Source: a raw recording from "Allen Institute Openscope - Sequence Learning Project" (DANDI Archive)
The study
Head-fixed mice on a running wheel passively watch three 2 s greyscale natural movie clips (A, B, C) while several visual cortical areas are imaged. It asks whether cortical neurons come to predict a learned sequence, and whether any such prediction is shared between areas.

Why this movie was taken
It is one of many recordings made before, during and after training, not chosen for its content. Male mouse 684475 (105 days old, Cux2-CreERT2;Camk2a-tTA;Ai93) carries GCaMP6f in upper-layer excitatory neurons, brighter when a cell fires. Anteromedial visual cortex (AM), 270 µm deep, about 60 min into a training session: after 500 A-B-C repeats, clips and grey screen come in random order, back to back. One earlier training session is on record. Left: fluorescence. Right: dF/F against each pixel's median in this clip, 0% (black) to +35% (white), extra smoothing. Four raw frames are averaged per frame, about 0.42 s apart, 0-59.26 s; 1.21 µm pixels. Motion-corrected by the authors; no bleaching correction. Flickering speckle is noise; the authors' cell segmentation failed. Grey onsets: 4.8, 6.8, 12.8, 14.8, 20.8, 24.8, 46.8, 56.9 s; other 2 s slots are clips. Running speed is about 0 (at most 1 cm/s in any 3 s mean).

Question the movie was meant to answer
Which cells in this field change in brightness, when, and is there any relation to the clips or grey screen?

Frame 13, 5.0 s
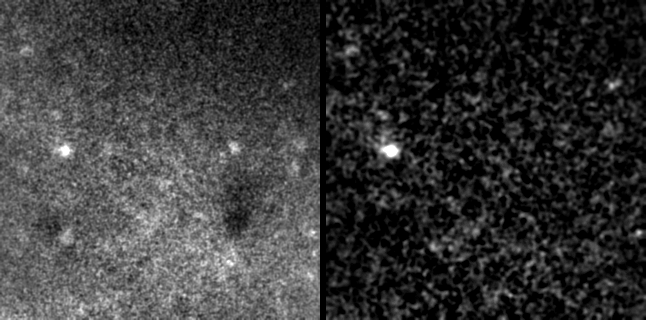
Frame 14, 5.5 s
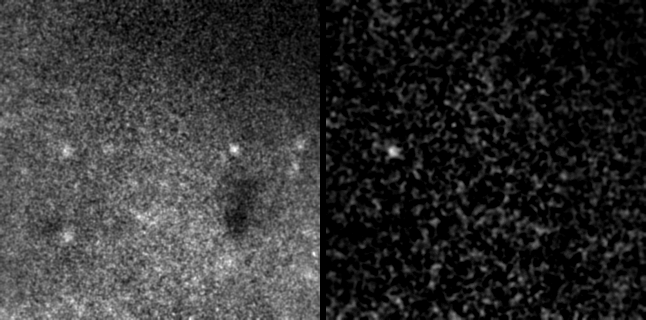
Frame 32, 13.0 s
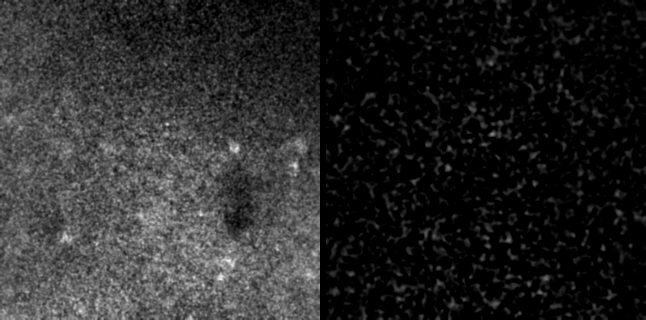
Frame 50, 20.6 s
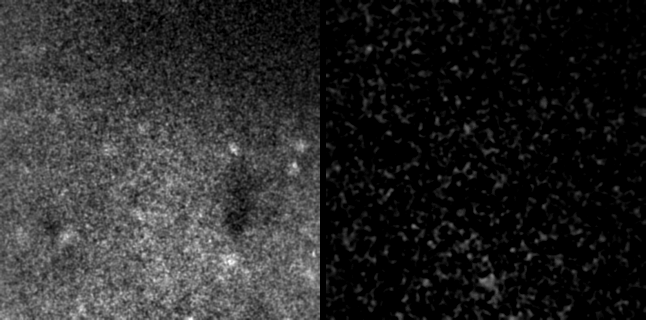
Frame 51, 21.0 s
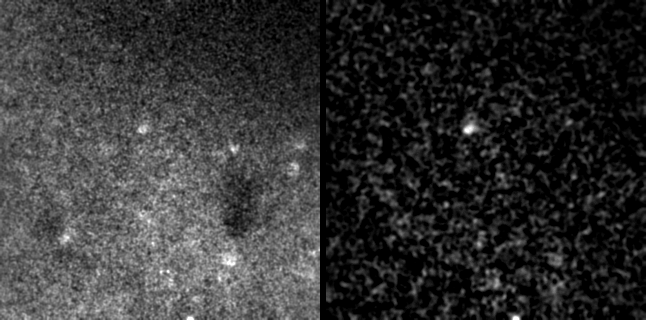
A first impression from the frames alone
One neuron's six strong bursts all begin within a frame of a stimulus change, into grey or into a clip. Seen: strong rises at 5.0, 25.2, 31.1, 45.0, 57.2 and 59.3 s, three into grey and three into clips, most fading within about 1 s. The first signs at 4.6, 24.8 and 30.7 s fall at or just before the change, so frames of 0.42 s cannot tell a change response from anticipation of the regular 2 s rhythm. Inference: the cell may signal any abrupt change, or expect one, regardless of image. Rough chance estimate: a window of one frame either side covers about 40% of a 2 s slot, so six of six has a chance near half a percent for one cell, but close to a tenth after picking among about fifteen. Many changes evoke nothing in it, so any lock is unreliable.

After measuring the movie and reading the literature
One neuron fires mostly as clip B ends
One neuron in a mouse watching short film clips does burst around stimulus changes, and a cell in the same place on two earlier days does too, but it responds after only 8 of 23 endings of clip B and 5 of 67 other boundaries, so ordinary, unreliable tuning to one clip's ending explains it better than a signal for any change.

The first reader's observation holds. A soma on the side away from the vessel brightens by 21-48% six times in a minute, 6 of 6 bursts beginning within about one frame of a stimulus boundary. A weaker seventh follows a C>C boundary. Averaging four raw frames blurs onset by 0.42 s but cannot create the bursts; in-plane shifts are under 0.35 pixel, field brightness does not rise consistently with them, and the display's clip-wide median cannot align them to stimuli. Axial motion was not measured directly. Other bodies show no common locking. Alone, six events in one chosen cell are weak evidence (p 0.023, uncorrected).

Two movies of the same mouse, 3 and 4 days earlier, contain a body within 2-3 pixels of the expected place. It bursts near boundaries too (circular-shift p 0.006, phase fixed from the first movie). Identity over days is inferred.

Pooling 90 boundaries, 57 of 67 true changes evoke nothing, and same-stimulus boundaries do as well as changes (3/23 against 10/67). Which clip has just ended matters more: 8 of 23 B endings against 5 of 67 others (p 0.003; p 0.002 over eight labels). A time-resolved search not restricted to boundaries also lands on the 0.4 s after B ends (p 0.0005). The two other days alone give 4/14 against 2/46 (p 0.023).

Against this: the main movie alone is not significant (4/9 against 3/21, p 0.15), nor is day 101 (p 0.22); five responses do not follow B; B fails 15 of 23 times; and label preferences are common among other bodies, 9 of 21 on day 102.

The cause is untested. Some responses rise before the boundary (4 of 10 with a usable frame, against 0 of 26 frames for six onset cells in other mice), but not specifically at B endings (3 of 7 against 1 of 3), and the time stamp may mark the start of each average. So B's last frames, B's removal and anticipation cannot be separated.

I read it as one ordinary, unreliable movie cell with a preferred moment around B's end. Late-clip cells exist in another mouse, and movie-fields are known in AM-PM. Expectation of the trained successor C is not excluded, but 2 of 7 B endings already evoked responses on the day with no earlier training on record. No source paper was found. A full-session trace aligned to B, with the clip frames, would decide.

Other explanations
1. General response to any abrupt change (about 15%). For: bursts into grey and into clips; 5 of 13 responses do not follow B. Against: 57 of 67 changes give nothing, and responses concentrate on B endings. Repeats of a clip also contain a cut; the only true no-change boundaries, grey>grey, gave 0 of 4, uninformative at this rate.

2. Anticipation of the 2 s rhythm (about 7%). For: 4 of 10 responses with a usable frame show z>2.5 before the boundary, against 0 of 26 frames for six well-locked onset cells in two other mice. Against: whether the stamp marks the start or middle of the four-frame average is unknown; if the start, those frames extend past the boundary. A pure rhythm signal should not care which clip is ending. Those onset cells were chosen for late, regular phases, so the comparison is biased.

3. Learned expectation of C after B (about 5%). For: fires at B's end whatever follows. Against: 2/7 on the day with no earlier training on record, 2/7 and 4/9 on training days; no detectable change, but too few to exclude one.

4. Chance after choosing one cell and noticing one label (about 10%). For: label selectivity in one minute is common, with 9 of 21 bodies at p<0.05 on day 102, 3 of 25 on day 101 and 1 of 17 in the main movie. Against: phase and B bias recur on other days.

5. Imaging artefact or movement (about 3%). Against: shifts under 0.35 px and no consistent field-wide change. Running is near zero here and about 30 cm/s on day 101, with similar bursts.

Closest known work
Nearest: PMC10619982 (passages read). 97% of tested thalamo-cortical units, AM-PM included, have movie-fields; AM-PM latency 91 ms. Same: area and kind of tuning. Differs: electrical recording, one long movie, no clip-ending analysis in the passages read.

PMC8397750 (passages read): mouse V1 excitatory cells answer repeated movies with sparse episodes fixed in movie time but unstable in gain over weeks. Differs: V1, a 30 s movie without cuts.

PMC10849505 (passages read): V1 L2/3 grating sequences; after training more cells are active near element onset or just before the next transition. Differs: 250 ms gratings, V1.

PMC13496207 (passages read): ramps in visual and parietal cortex during passive stimulation reflect stimulus-evoked timing, not prediction, and occur in naive mice; different stimuli.

PMC7043888 and PMC12094227: abstracts only.

Left as new: only one further example, in AM, placed near a clip's end with random clip order.

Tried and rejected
- Whole-field flash, in-plane shift or focus change as the cause: not supported. A first version of the shift script failed.
- Screen light leak as a timing marker: no grey/clip difference in the dark corner (399.3 against 399.9, SE 0.5).
- General boundary locking of the field: absent in the main movie (R 0.09); weak in the others (R 0.10-0.23).
- Change against repeat: no difference, 10/67 against 3/23.
- Early rises as proof of late-B tuning: dropped, as they do not separate B endings from other responses.
- Start- or mid-frame stamps: population mean responses too weak to settle it.
- My a check count of 3/43 for the two other days was wrong; it is 2/46.
- B ending at 12.8 s on day 102: z reaches 9.5-9.7, but it is scored as a non-response because activity was already high.
- Full-rate trace and whole session: not available.

